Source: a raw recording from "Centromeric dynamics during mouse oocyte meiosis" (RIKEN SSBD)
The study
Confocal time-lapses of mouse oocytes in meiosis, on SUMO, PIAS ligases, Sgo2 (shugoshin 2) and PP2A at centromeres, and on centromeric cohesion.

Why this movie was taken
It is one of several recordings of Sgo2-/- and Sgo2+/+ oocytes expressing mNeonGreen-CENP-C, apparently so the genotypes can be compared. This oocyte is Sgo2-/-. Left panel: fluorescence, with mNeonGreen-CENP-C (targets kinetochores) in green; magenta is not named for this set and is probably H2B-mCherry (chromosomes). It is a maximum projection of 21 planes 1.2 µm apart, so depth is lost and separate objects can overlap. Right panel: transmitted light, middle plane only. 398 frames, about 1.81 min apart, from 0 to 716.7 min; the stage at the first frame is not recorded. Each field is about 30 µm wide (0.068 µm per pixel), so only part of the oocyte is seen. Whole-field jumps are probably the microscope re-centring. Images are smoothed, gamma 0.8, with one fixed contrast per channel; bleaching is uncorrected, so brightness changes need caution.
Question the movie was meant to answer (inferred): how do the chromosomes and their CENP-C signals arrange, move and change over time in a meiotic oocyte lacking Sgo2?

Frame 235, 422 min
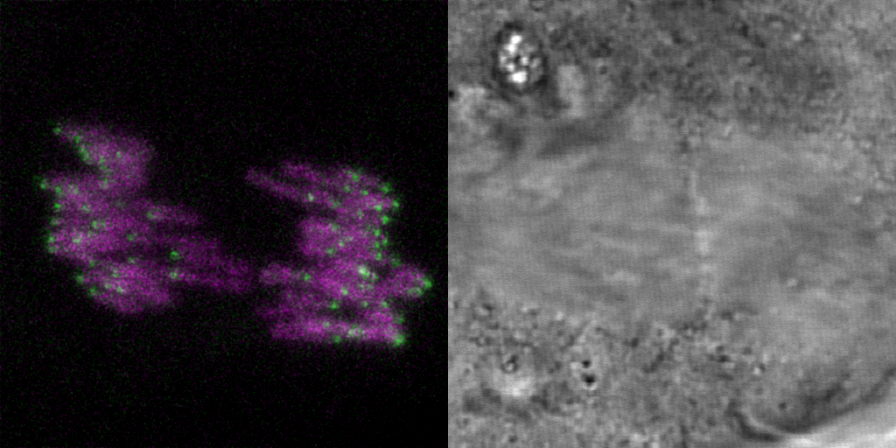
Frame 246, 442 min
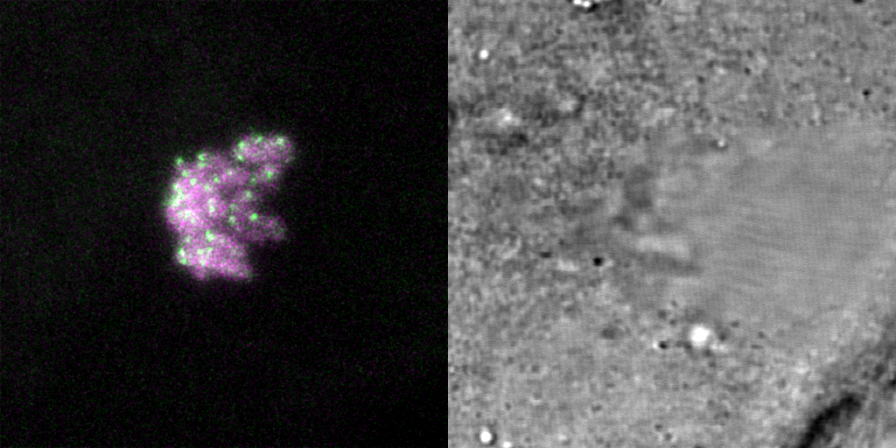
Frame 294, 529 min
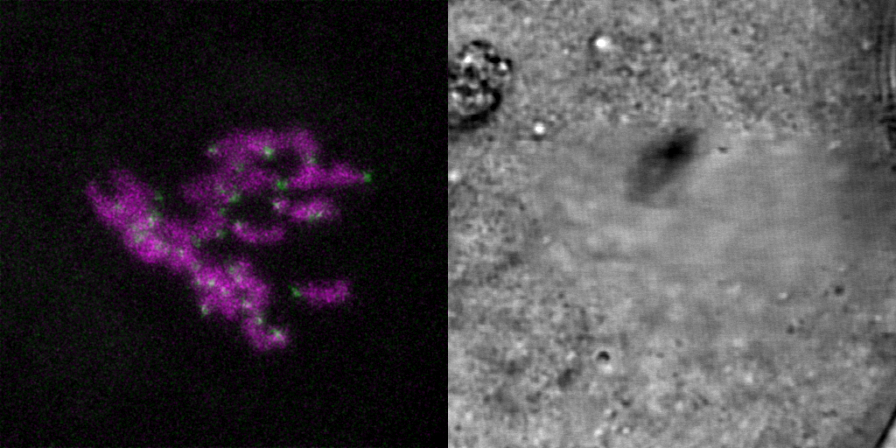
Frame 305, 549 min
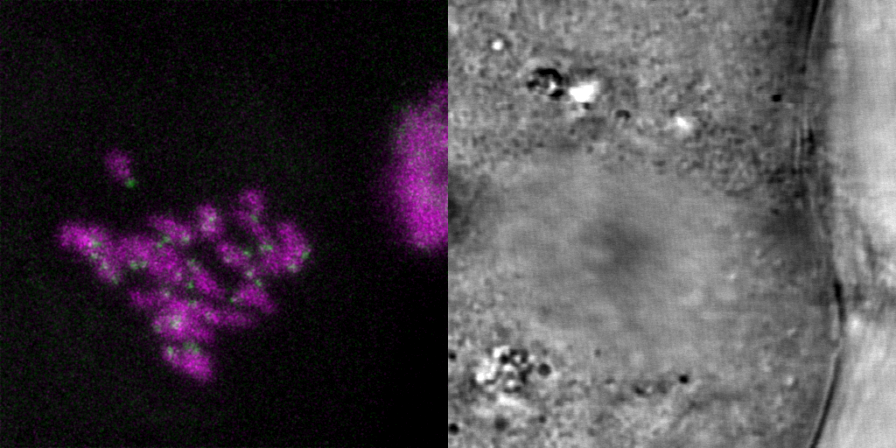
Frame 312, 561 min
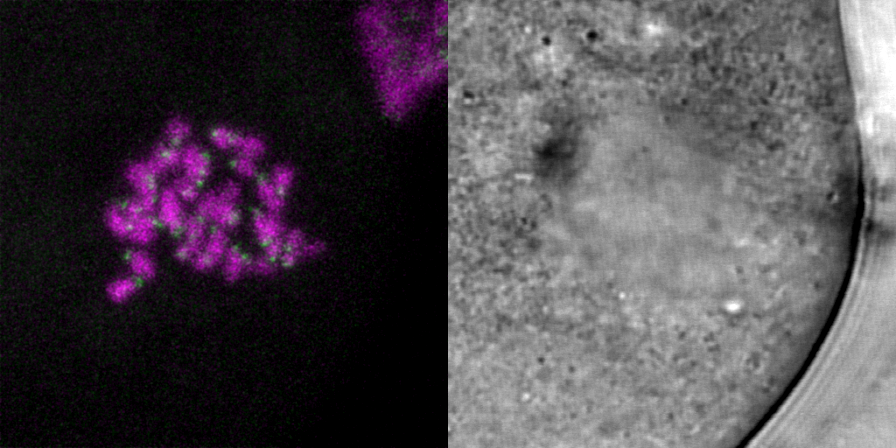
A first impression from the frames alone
The first body to leave the set may still carry a close pair of CENP-C foci. Seen: the projecting body at 469 min, and the isolated body on the same side at 511 min, each seem to show two close CENP-C spots at one edge. Most later outliers show one. Established: a dyad with intact centromeric cohesion should show two adjacent sister kinetochores. Inference: at least one chromosome may have kept its sisters together after anaphase I without Sgo2, and then parted later or never. This would make cohesion loss incomplete or staggered, which the notes do not consider. Identity between 469 and 511 min is not proven.

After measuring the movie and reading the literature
A two-spot chromosome body lingers without Sgo2
In one mouse egg cell lacking the cohesin protector Sgo2, one chromosome body kept two centromere spots and roughly twice the DNA signal of most single-spot rods for about an hour after the first division; what held it together, and whether it then split, was not shown.

Sgo2 protects the cohesin that joins sister centromeres through the first meiotic division. Without it, sisters should be free once anaphase I begins. The first reader suspected that one body leaving the retained set still carried paired kinetochores.

Two tests that would decide the cause cannot be run here: depth in the raw z-stacks, and REC8 or catenation at this stage. One measurement also goes against a general reading: across the whole set in frames 284-288, close CENP-C spots are no commoner than random placement.

The observation itself holds, for one body in one oocyte. The body at 469 min and the one at 511 min are the same object, followed by eye from about frame 256 to 288, roughly 58 min. Of nine clean late frames, eight show two clear spots. Its chromatin signal is steady at 113-122 thousand units, against 52-67 thousand for 11 of 12 single-spot measurements 9-30 min later. The rule is not clean: a few later single-spot objects reach 88-95 thousand, and one small object shows two spots. Two chromatids remain the best reading, at about 80%. A neighbouring body looks alike.

Preserved cohesion is less well supported. The spots splay to about 2 µm near 475 min and then close to 0.5-1 µm. In anaphase I only 4% of the brightest spots here have a neighbour within 0.6 µm, against 41% in one wild-type oocyte and 12% and 17% in two other Sgo2-/- oocytes. The gap narrows in telophase, where one Sgo2-/- movie (0.37) approaches wild type (0.46). Ogushi 2021 reports that REC8 leaves all three sites at anaphase I onset in this genotype. Two chromatids lying side by side in the compact mass, by contact or leftover DNA linkage, is favoured by elimination, not shown. They may even have met there, since single-spot rods occupy the region just before the body forms.

At 523-531 min the region opens into arms with a spot at each tip. A neighbour overlaps it just before, so this split is likely, not proven. Maximum projection could make two unrelated chromatids look like one body; long common motion argues against that but does not exclude it.

No other Sgo2-/- movie can test this: one never divides, two end compact or crowded. Wild-type second-meiosis outliers show paired spots, as expected. The likely source paper could not be read. Rattani 2013 scored the defect on spreads without timing. What is left as new is a live single case: two spots on one body do not by themselves show intact cohesion.

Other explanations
1. Residual cohesin on this chromosome (the first reader's inference). For: steady two-spot body; across the whole set in frames 284-288 close spots are no commoner than random placement (0.28 against 0.27 within 0.7 µm), so pairing was not shown to be general and these bodies may be exceptions. Against: splay to about 2 µm; spaced spots in anaphase I; published REC8 loss. About 20%. Needs REC8 staining; cannot be run here.
2. Two non-sister chromatids touching or overlapping in depth. For: maximum projection; single-spot rods are visible in that region in frames 248-254 and the body takes shape at 255-257, so they may have met there. Against: common motion for about 58 min. About 20%. Needs raw z-stacks.
3. One large chromatid with a split or noisy focus. For: single-focus objects reach 88-95 thousand units. Against: foci up to about 2 µm apart, two in 8 of 9 clean frames. About 8%.
4. Saturation or display. Against: both spots and content persist once saturation ends. Under 3%.

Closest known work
PMC8629431 (Ogushi 2021; passages read) is nearest. Same: Sgol2-/- mouse oocytes through the same stage; REC8 lost from arms, centromeres and pericentromeres at anaphase I onset. Differs: fixed REC8 staining; the passages read do not follow a lingering two-spot body. PMC3816256 (Rattani 2013; passages read). Same: sister centromere cohesion not maintained after meiosis I in sgol2 mutants; partial-rescue constructs give mixed dyads and single chromatids. Differs: end-point spreads, no timing. PMC12436617 (passages read): cites Ding 2018 for SUMO/PIAS maintaining pericentromeric cohesin after anaphase I. PMC8013787 (passages read): background. PMC3240746 (abstract in search): catenation can hold yeast minichromosome sisters. PMC5612927, PMC7617652, PMC5454377: abstracts only. Left as new: the live course of one such body, in one cell.

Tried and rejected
Share of total chromatin as a dyad test: dropped, overlap in the compact set inflates it. First neighbour test: its noise threshold gave 100-276 peaks per frame in bright movies, so its genotype comparison was dropped; its low-count main-movie result for frames 284-288 is kept because it shows no excess of close spots. Fixed-number neighbour test: the telophase version separates genotypes less well (N=35: main 0.24, other Sgo2-/- 0.19 and 0.37, wild type 0.46), so the support is modest and rests on one matched wild-type cell. Wild-type L3 gave 0.28 (N=50) and 0.42 (N=70), but on second-meiosis frames, so it is not matched. Frames 286 and 288 in checks were assigned to the wrong body and are withdrawn. Registration failed once and was redone. The arms could not be tracked past frame 295, and their summed content was not compared with the body.

